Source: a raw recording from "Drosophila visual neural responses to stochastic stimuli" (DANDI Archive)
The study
The authors altered ion channel expression in single cell types of the fly motion-detection circuit to ask how the timing of excitatory and inhibitory inputs sets the speed tuning of the direction-selective T4 (light edges) and T5 (dark edges) neurons.

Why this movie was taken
It is one of many recordings of manipulated flies and genetic controls, not chosen for what it shows, so it may be uneventful. This living female fly carries RNAi against the calcium channel cacophony in CT1, an inhibitory amacrine input to T4. T4 and T5 in the optic lobe express GCaMP6f (brighter when calcium rises), imaged by two-photon at 930 nm. Left: fluorescence, fixed contrast. Right: dF/F against each pixel's 25th percentile in the clip, black -35.6% to white +565.9%, dim pixels damped. The clip covers the first 59.69 s (195 frames, 4 raw frames averaged each, about 0.31 s apart), raw frames 1-780 of 12762; times assume 13 Hz, though the series header says 3 Hz. Frames appear already motion-corrected, so black margins and jumps can occur. Visual stimuli were used in the session, but what was shown here is not stored; horizontal stripes or uniform flicker are probably stray stimulus light. Scale not recorded; orientation may be rotated or mirrored.

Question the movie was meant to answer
When, where and how strongly does calcium change in T4 and T5 neurons of this fly during the session?

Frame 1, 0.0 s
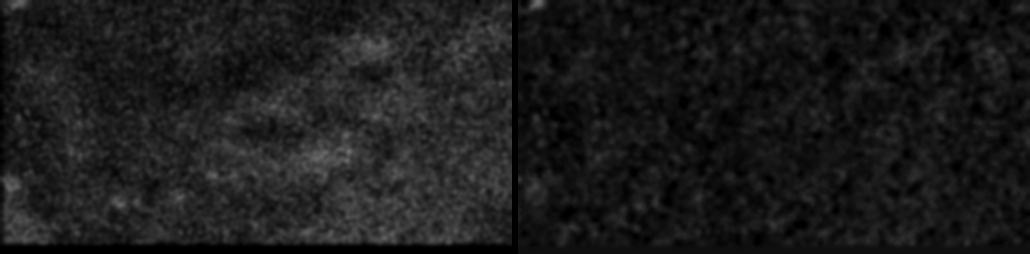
T4 and T5 are the fly's first strongly direction-selective neurons. In work on other flies, T4 dendrites in medulla layer 10 collect excitation from Mi1 and Tm3, flanked by inhibition from Mi9 on one side and from Mi4, C3 and CT1 on the other; T5 does the equivalent job for dark edges in the lobula. Their axons sort into four lobula plate layers by preferred direction. The relative timing of these inputs sets which direction and speed drive each cell. CT1 is a single GABAergic amacrine cell whose terminals act almost independently, column by column. Cacophony is the main presynaptic calcium channel, so its knockdown should weaken or reshape CT1's inhibition, although this clip alone cannot show that.

At the start, the T4/T5 population is near resting calcium. GCaMP6f gives a dim, diffuse glow, probably from densely packed neurites, with somewhat brighter patches in mid-field and a few compact spots at one edge that could be axon terminals or cell bodies. The dF/F map is almost uniformly low, and its fine mottling is mostly photon noise. Only a small spot at one corner stands above baseline, perhaps an active neurite or an edge effect of motion correction. No layer or group of columns is responding yet.

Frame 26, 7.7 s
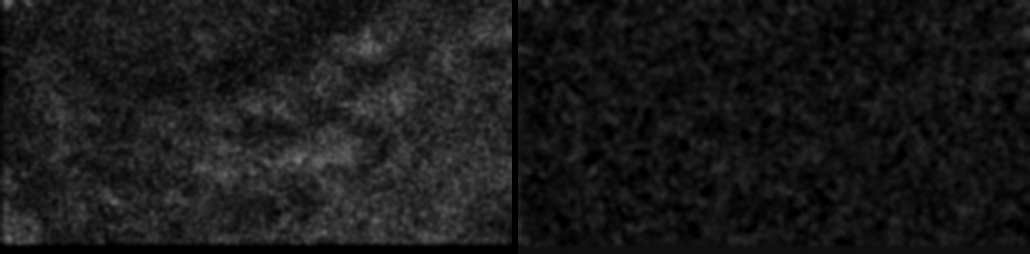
The T4/T5 population stays at resting calcium for these first 8 s. No layer or cluster of columns rises above the noise in dF/F, and the brighter mid-field neurites keep their arrangement and roughly their baseline GCaMP6f signal. In other flies, T4 and T5 respond little unless an edge moves in their preferred direction, because excitation must coincide with release from inhibition to bring them past threshold. This quiet therefore probably means no effective motion stimulus was reaching these cells, though the stimulus record is missing. Weakened CT1 inhibition, if the knockdown worked, produces no visible bursts here. A steady rise in calcium could still be hidden, since each pixel is compared with its own baseline.

The corner spot comes and goes within the first few seconds and then fades, so an edge effect of motion correction now seems likelier than an active neurite. The compact edge spots also dim slightly, perhaps from a small focus shift or a little calcium decline.

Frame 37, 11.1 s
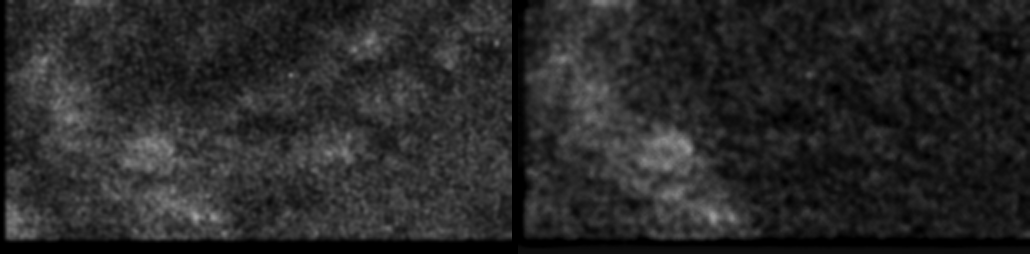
A moving light edge is probably now driving T4 cells, giving the first clear calcium response in the clip. From about 8.6 s fluorescence climbs evenly across the whole field, over bright and dark tissue alike, as stray light from a gradually brightening screen would do. That background rise is not calcium. The local response comes on top of it: dF/F lifts faintly near one flank at 10.5 s, a broad patch of flank neurites reaches about 200% at 10.8 s, and by 11.1 s activity runs along an oblique band to a compact patch and a streak beside it, still at roughly 200%. The brighter mid-field neurites stay near baseline, so resting glow did not predict which processes would respond.

The front advances from the flank toward mid-field, as expected if an edge excites successive columns of the retinotopic map in their preferred direction. The band could be one lobula plate layer of axon terminals, although the anatomy is not identified. A small brain shift accompanies the rise, but neurites outside the band keep their arrangement, so it cannot explain the spread. Any effect of CT1 knockdown cannot be judged without controls.

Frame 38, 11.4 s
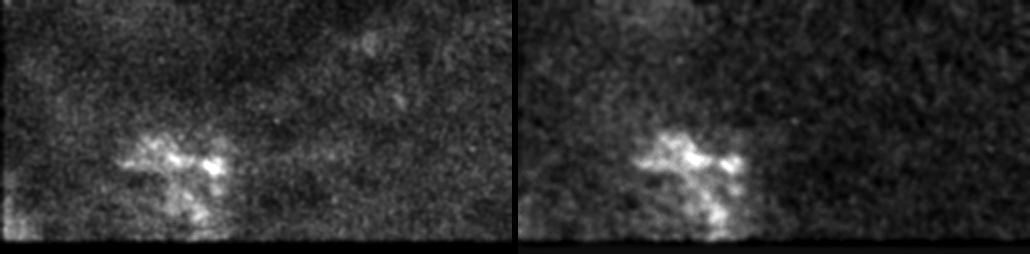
The calcium response has sharpened into a compact cluster of T4/T5 processes. Within about 0.3 s, several discrete spots climb from roughly 200% to near the top of the dF/F scale (about 500% and above), while the upper part of the oblique band falls most of the way back toward baseline. The spots, a few of them joined by fainter strands, look like individual axon terminals or small bundles, so a limited set of neighbouring columns is probably strongly driven. Because the optic lobe maps visual space, activity rising here as it fades along the band is what a moving edge passing from one group of columns to the next would produce.

The trailing fade is quick but not implausible: GCaMP6f takes about 0.43 s to fall by half in strongly driven fly motor terminals (PMC4846379), and the weakly driven flank may clear its calcium sooner. A mid-field patch also dims slightly, so a little movement is present. Unresponsive neurites nevertheless shift far less than the active site does, which makes neural travel the better reading.

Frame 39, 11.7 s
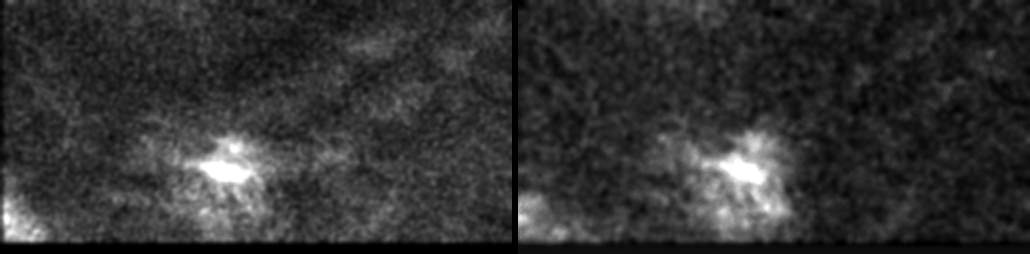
The calcium response keeps moving through the T4/T5 processes, now concentrating in one elongated core. The two brightest spots of 11.4 s give way to a continuous patch at or above the top of the dF/F scale (about 566%), so its true peak is hidden. Processes on the flank that responded first drop sharply, while dimmer ones on the far side of the core rise for the first time. This is the second successive step in the same direction, about as long as the first, which fits an edge moving at steady speed and recruiting neighbouring columns in turn. The core is perhaps a tight group of strongly driven terminals.

A separate group at the corner also brightens, from about 40% to 180% above the background in 0.3 s, and may be a second site excited by the same part of the scene. Faint mid-field streaks change shape, so the brain is moving a little. Neurites away from the cluster stay nearly in register, however, so the step itself is mainly real calcium entry reaching new cells as calcium clears from the earlier ones.

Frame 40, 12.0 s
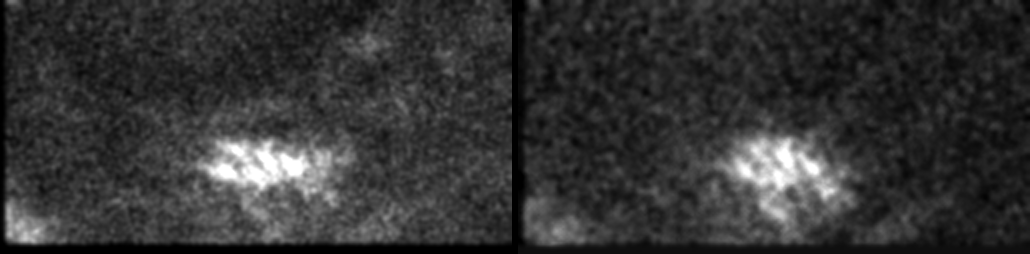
The calcium response has spread again in the same direction through the T4/T5 processes, the third such step in about 1 s. Where one saturated core lay at 11.7 s, GCaMP6f now picks out four or so separate elongated spots near the top of the dF/F scale, with dimmer strands between them. The far-side spots lie in tissue that was near baseline 0.3 s ago, while the trailing flank falls most of the way back. The repeated, evenly spaced steps fit a moving edge exciting neighbouring columns in turn, each terminal responding as the edge crosses its receptive field.

The slanted, similarly oriented spots look like individual axon terminals or small bundles, so my single core was probably several processes merged by saturation or by movement within the averaged frame. The corner group falls back about 0.6 s after it began to rise, the rise and fall of a brief response. A control fly from the same study shows a comparable ordered sweep during the same second of its recording, so shared visual drive explains the travel far better than accidental brain movement.

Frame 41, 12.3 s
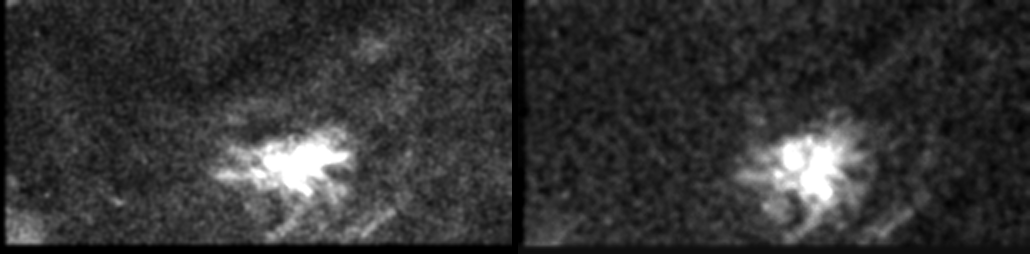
The T4/T5 response intensifies and shifts a fourth step the same way. The separate spots of 12.0 s give way to a larger saturated mass with a rounded lobe beside it, centred toward the advancing side, while the trailing processes fall to a low dF/F. Fresh calcium entry in the newly bright terminals is the likely driver, because GCaMP6f climbs well above its level 0.3 s earlier over a broad patch.

Thin, straight, roughly parallel processes now stand out beside the cluster, one of them joining it. They are probably axons or main neurites of the T4/T5 cells that feed these terminals, carrying calcium while their columns are excited; similar thin processes appear beside the active terminals in a control fly.

Individual spots do not keep their shapes between frames, as expected when each terminal is bright for only about 0.6-0.9 s and new ones keep joining. A small movement may blur some of them, but the neurites ahead of the cluster remain nearly in register.

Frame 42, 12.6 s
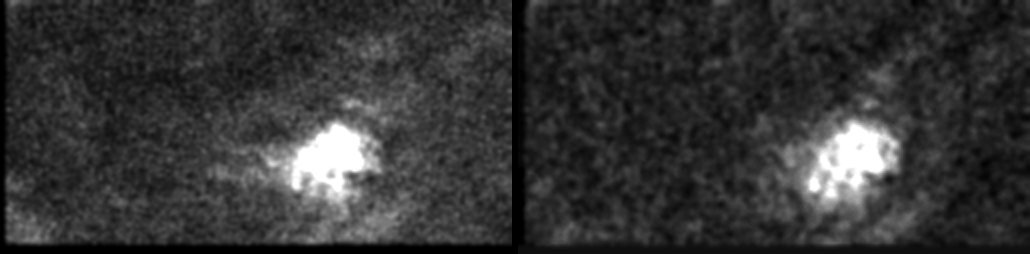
The strong T4/T5 response moves a fifth step the same way, with a dense group of processes now above the dF/F ceiling in tissue that was only moderately raised 0.3 s ago. The rounded lobe on the trailing side drops from saturation to a low dF/F, while a few compact spots, probably individual terminals or small bundles, stay bright along the trailing edge. Calcium is still high in this population and shows no sign of ending.

The trailing sites typically lose about 60% of their signal in 0.3 s. That is somewhat faster than GCaMP6f clears from heavily stimulated fly motor terminals, yet trailing sites in a control fly fall just as fast while its resting layers stay in place. Brief calcium entry followed by prompt clearance is therefore enough, and no sliding layer is needed. The straight processes seen at 12.3 s have nearly vanished, which suits neurites that were briefly active, though a slight focus change could add to it. Five steps in one direction as the screen brightens make a light edge crossing successive T4 columns the best explanation.

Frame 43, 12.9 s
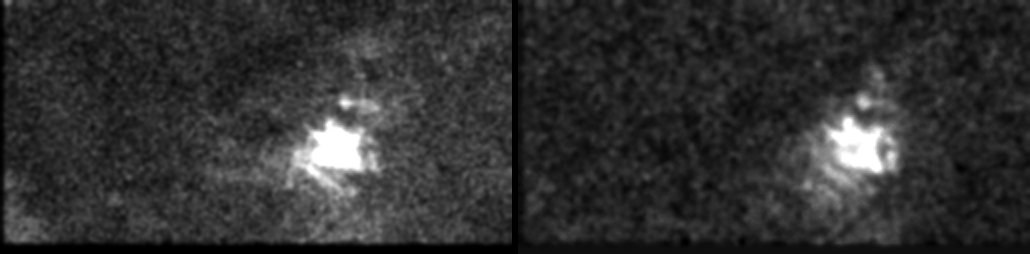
The T4/T5 response holds its strength but stops advancing. Most of the saturated core occupies the same tissue as in the previous frame, so calcium probably remains high in many of the same terminals, though saturation still hides whether it is rising or falling. The active area contrasts with earlier steps by shrinking: the compact spots on the trailing edge fall from near the dF/F ceiling to low values, leaving a few faint oblique streaks.

On the opposite side, a small round spot with a faint strand brightens to a moderate level, separate from the core. It is perhaps another terminal or varicosity being recruited.

The stray light has almost levelled off, so the edge has probably crossed most of the screen. The front may have reached the last columns that this edge, or this imaging plane, includes, with calcium in the trailing columns clearing behind it. The core changes outline a little, and a small residual movement could contribute.

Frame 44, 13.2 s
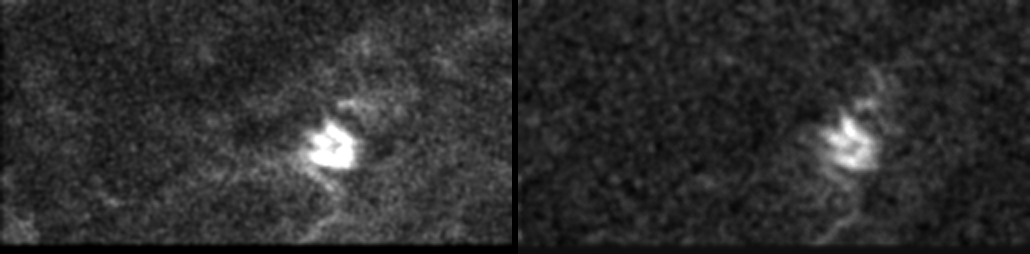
The T4/T5 response weakens for the first time since it became strong. Most of the core drops below the dF/F ceiling, to very roughly 300-500%, with only small peaks near the top, and the active area shrinks. A partial fall of this size within 0.3 s is compatible with calcium clearance and GCaMP6f decay, so calcium entry has probably slowed. The rim on the formerly advancing side falls almost to baseline, perhaps because its columns were only briefly driven; a little brain movement may add to that loss.

With less saturation, the core resolves into two short prongs and a broader base around a dimmer centre. A thin, bent process now runs from near the core to the field's edge, with modestly raised dF/F along part of it. If they connect, the core may be the branched terminals of one or a few cells and the process their axon, fewer columns than I suggested at 11.4 s. The neighbouring small round spot blurs and dims, so it shows no sustained recruitment.

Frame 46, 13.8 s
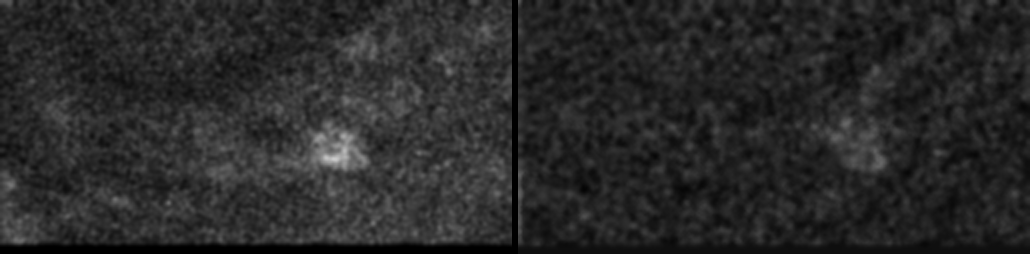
The T4/T5 response is collapsing toward rest, about 3 s after it began. Above the raised background, the core roughly halves in each 0.3 s, from about 400% at 13.2 s to 190% at 13.5 s and 95% at 13.8 s. A steady halving suits calcium extrusion and GCaMP6f unbinding once entry has stopped or nearly stopped, probably because the edge has passed and excitatory drive has ended. Blurring of the two prongs suggests slight movement as well.

The remaining glow stays where the core was, so this active tissue is still in view and its calcium has really fallen. No neighbouring group takes over, which marks the end of the sweep through the columns in this plane. The even background remains about 45% above its starting level because the screen probably stays bright; that offset is not calcium.

The bent process disappears within 0.3 s. It was dimmer than the core and so would reach the noise sooner, but its suggested role as the core's axon remains untested.

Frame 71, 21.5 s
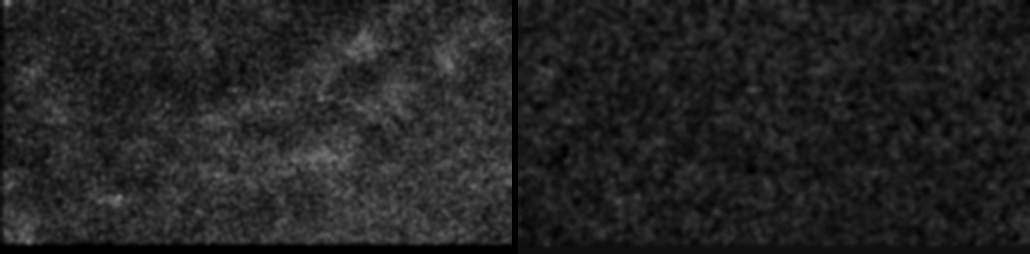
The T4/T5 population returns to resting calcium and stays there. The last of the response, about 95% above background at 13.8 s, is indistinguishable from noise by about 14.5 s, which suits calcium extrusion and GCaMP6f unbinding with no further entry. No second response follows through 21.5 s. Excitatory drive has therefore probably stayed below threshold. If CT1 inhibition is weakened, it leaves no visible lingering activity here.

The whole field nevertheless stays about 40% above its starting level in dF/F from 14 s until about 21 s. The offset is the same over bright neurites and dark gaps, so it is stray light from a screen that probably stays bright, not raised calcium. A bright but unmoving scene leaves these cells silent, as expected of motion detectors. At 21.5 s the background is just starting to fall.

The dim mid-field neurites keep the arrangement they had before the response, so the silence is not a lost focal plane. One resting patch lies where the fading core was brightest in raw fluorescence, so part of that brightness at 13.8 s was baseline GCaMP6f and stray light.

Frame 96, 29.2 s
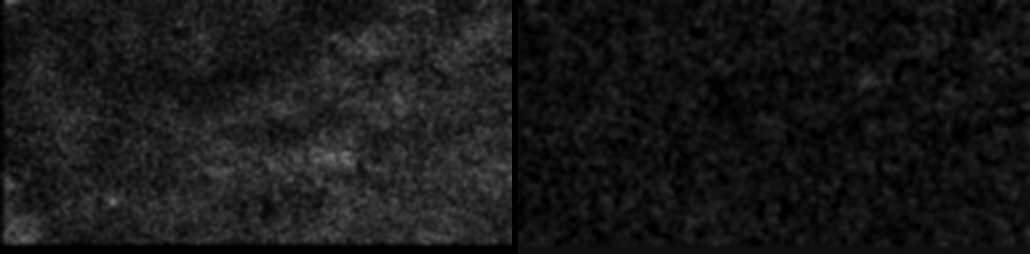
A moving dark edge probably draws a weak response from the T5 cells. Background light falls evenly across the field from about 21.5 to 25.5 s, as the screen probably darkens, and during that fall a faint calcium signal travels through the neurites. It begins as a loose patch at 23.7 s, occupies two adjoining patches at 24.0 s, reaches the bright mid-field resting patch by 24.6 s and is gone by 25.2 s. At most it stands about 100% above the background, roughly a fifth or less of the light-edge response.

The signal moves in the same direction, at a similar pace and through much the same band as the strong response at 10.8-13.8 s. In other flies, T4 and T5 terminals with the same preferred direction share a lobula plate layer (PMC6338461), so a dark edge following the path of the earlier light edge would fit well. The brain moves no more here than at rest, which argues against displaced anatomy.

From 25.5 to 29.2 s no group responds, and a dark, unmoving screen leaves the population silent. The earlier drop in the whole field is loss of stray light, not a coordinated calcium fall.

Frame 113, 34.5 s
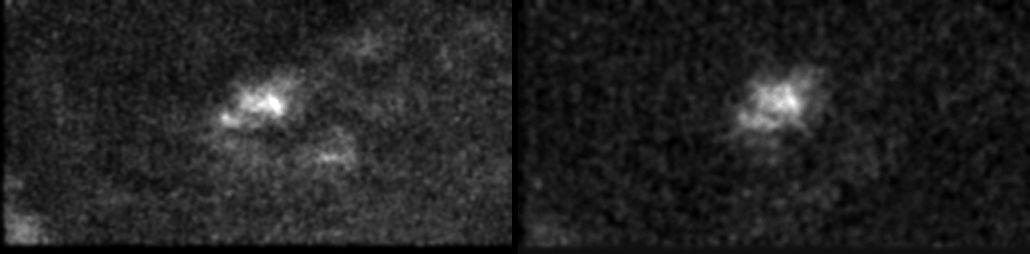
A second strong calcium response has begun in the T4/T5 population, probably T4 cells answering another light edge. Background light starts rising evenly again at about 33 s, and all groups stay at rest through 33.5 s. At 33.8 s a thin process and the mid-field resting patch brighten by nearly 100%. At 34.2 s a dim patch close to them rises to about 200%, and by 34.5 s it is a compact, two-lobed cluster at very roughly 300-500% with fine strands at its margins. These are probably the terminals and neurites of a few neighbouring cells.

The active site is moving away from the resting patch, which itself fades after 34.2 s. That is opposite to the first response, so the edge probably travels the other way. The cluster also lies beside, not within, the band that responded before, as expected if cells with the opposite preferred direction occupy an adjacent lobula plate layer, although the layer is not identified. It lights up in tissue that was dim at rest, and a low baseline inflates its dF/F. The corner group brightens modestly, as at 11.7 s, perhaps responding to the same scene.

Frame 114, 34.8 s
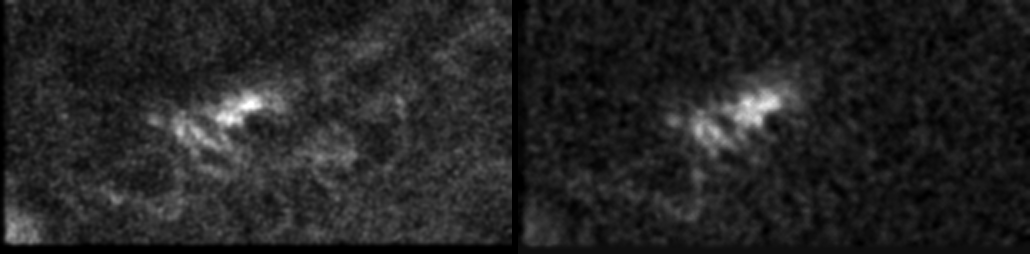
The second T4/T5 response now involves more processes at similar strength. The core stays very roughly 400-500% above baseline, so calcium remains high in these cells. A group of short, slanted, parallel processes beside it, on the side away from the mid-field resting patch, climbs from near baseline to about 200-350% within 0.3 s. They are probably terminals or fine branches of neighbouring cells. Their rise next to the still-active core suggests that excitation is reaching adjacent columns in turn, as a moving edge would do.

The core also loses its far flank, where the edge has probably passed and calcium is clearing. Faint curved strands appear around dark, rounded areas on the advancing side, one of them with slightly raised dF/F; these may be neurites of columns about to respond. The resting patch blurs, so a little movement within the frame is possible, but unresponsive neurites elsewhere keep their register. The background goes on rising, consistent with an edge still crossing the screen.

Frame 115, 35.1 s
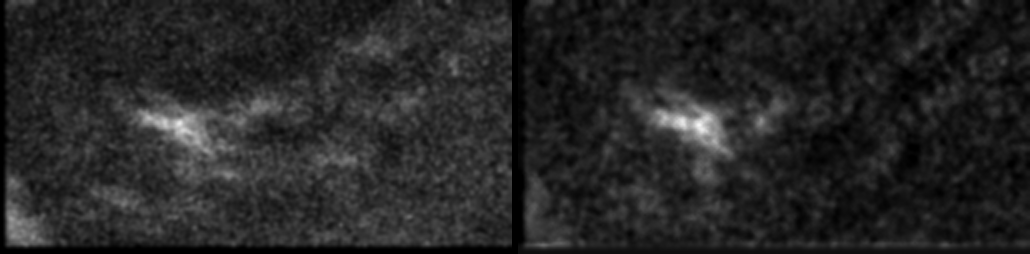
The strong calcium signal in the T4/T5 population moves wholly to the neighbouring processes. The slanted group that joined at 34.8 s climbs from about 200-350% to very roughly 400-550% dF/F and fills out into a wedge with a thin, tapering tail, probably several terminals or branches lying together. The original core meanwhile falls from about 400-500% to mostly 100% or less, leaving one small spot near 200%. This is another step away from the mid-field resting patch, as expected if an edge excites adjacent columns in turn.

The core loses typically nearly 80% of its signal in 0.3 s, faster than the trailing sites of the first response. The brain does move a little here: unresponsive neurites shift, the resting patch flattens into a streak and motion correction brightens the field's edge. That shift is only about a fifth of the step and runs the opposite way, so it may exaggerate the core's loss but cannot carry the active site forward. Calcium entry has really passed to the wedge.

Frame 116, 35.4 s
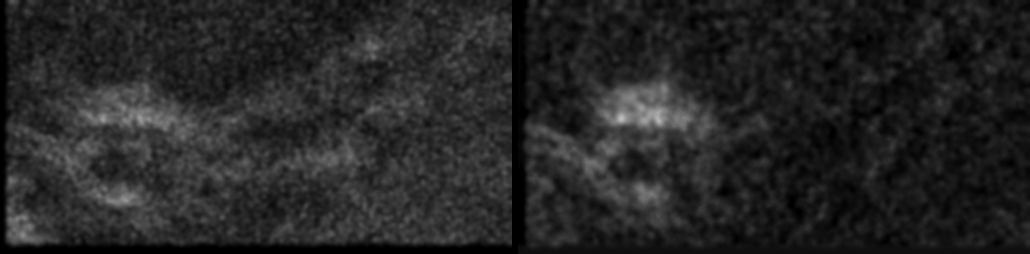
The second T4/T5 response weakens and spreads out as it takes another step away from the mid-field resting patch. The sharp wedge, very roughly 400-550% dF/F at 35.1 s, gives way to a broader, blurred band at about 250-400%. This band overlaps the wedge's far end and reaches into tissue that was near baseline, while the wedge's near end and tapering tail mostly fade. Calcium is still high in some of these terminals or branches, but entry may be slowing in others.

A curved strand of neurites also rises beside the band, skirting a dark, rounded area and ending near a compact spot, all at roughly 100-200%. The dark area could be an unlabelled cell body or a trachea. The strand is probably an active set of axons or finer branches serving the same columns, because it brightens as the front arrives and neurites elsewhere remain nearly in register.

The front is now approaching the flank where the first response began, so the two sweeps run along the map in opposite directions, as edges moving opposite ways would make them.

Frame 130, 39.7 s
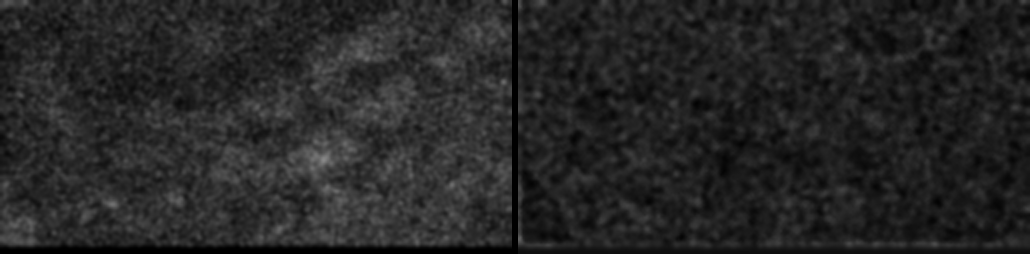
The second T4/T5 response finishes its sweep at the flank, and the population returns to rest. At 35.7 s the band has broken into short oblique streaks that lie one step farther along, with small peaks near 400% dF/F, and the curved strand sharpens too. By 36.0 s these processes have fallen to about 100% above the background, and by 36.3 s they are in the noise. Calcium entry has therefore stopped and cleared within about 0.6 s, probably because the edge has left these columns. A brief brain shift at 35.7 s opens the black margin, so it may have altered some outlines.

The response ends close to where the first one began, and each used its own band of neurites with almost no overlap. Cells with opposite preferred directions in adjacent lobula plate layers would explain both facts, although no layer can be identified here.

No group responds from 36.3 to 39.7 s. The even background climbs to a plateau by about 38 s, again probably a bright, still screen. No lingering activity shows that might suggest weakened CT1 inhibition.

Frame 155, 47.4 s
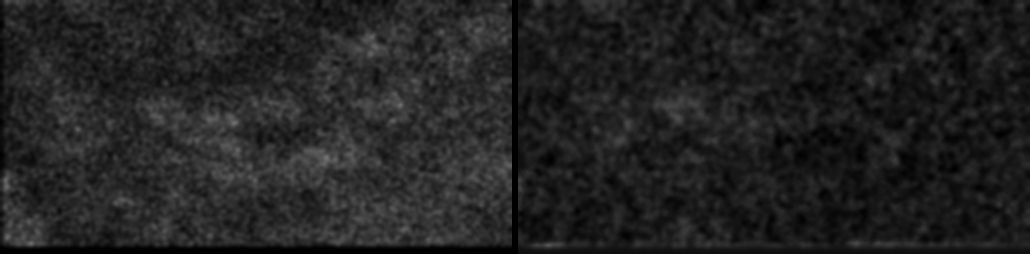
The T4/T5 population rests through the bright plateau, then gives a second weak travelling response as the background dims. No group responds from 39.7 to about 46 s; a faint streak at 40.9 s barely clears the noise. Background light then begins to fall at about 45.5 s. At 46.2 s the oblique mid-field band sharpens into a row of compact spots with little dF/F. At 46.8 s neurites near that row rise to about 100% above the background. By 47.1 s the brightest spot lies farther from the resting patch, and by 47.4 s a looser patch at about 75% lies farther still.

The signal travels away from the mid-field resting patch, through much the same band as the strong response at 34.2-35.7 s. A dark edge following the path of that light edge would do this, exciting T5 terminals that probably share a layer with the T4 terminals excited earlier. The response is several times weaker than the light-edge one, which could reflect this plane, the stimulus or the cells themselves. Whether reduced CT1 inhibition matters cannot be told without matched controls.

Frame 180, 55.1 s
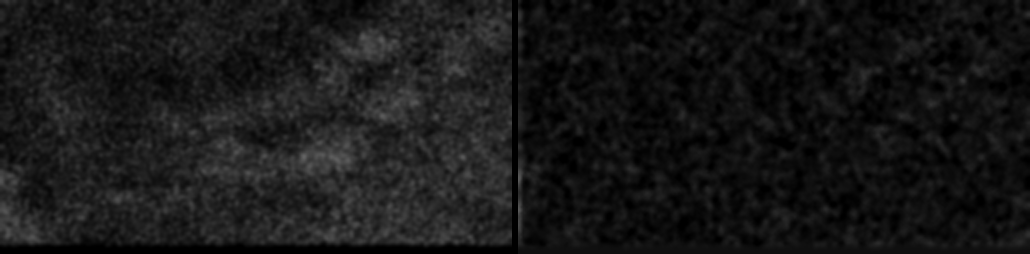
The T4/T5 population returns to rest after the weak response and stays silent. The loose patch of 47.4 s fades by about 48 s, with at most a faint trace nearer the flank, as the end of a weak sweep would look. From 48.6 to 55.1 s no layer or group of columns rises clearly above the noise, so excitation has stayed below threshold. If CT1 inhibition is weakened, that alone is not enough to make these cells visibly active at rest.

The whole field dims until about 51 s, by more than a quarter from the bright plateau, and then levels off. The loss is even across tissue and resembles the fall at 21.5-25.5 s, so it is mostly stray light going out as the screen probably darkens. Bleaching is minor: successive dark-phase levels differ by only about 3%. Neither is a calcium fall.

The resting patches keep their arrangement, sharpening and blurring slightly, so the silence is unlikely to reflect a lost plane.

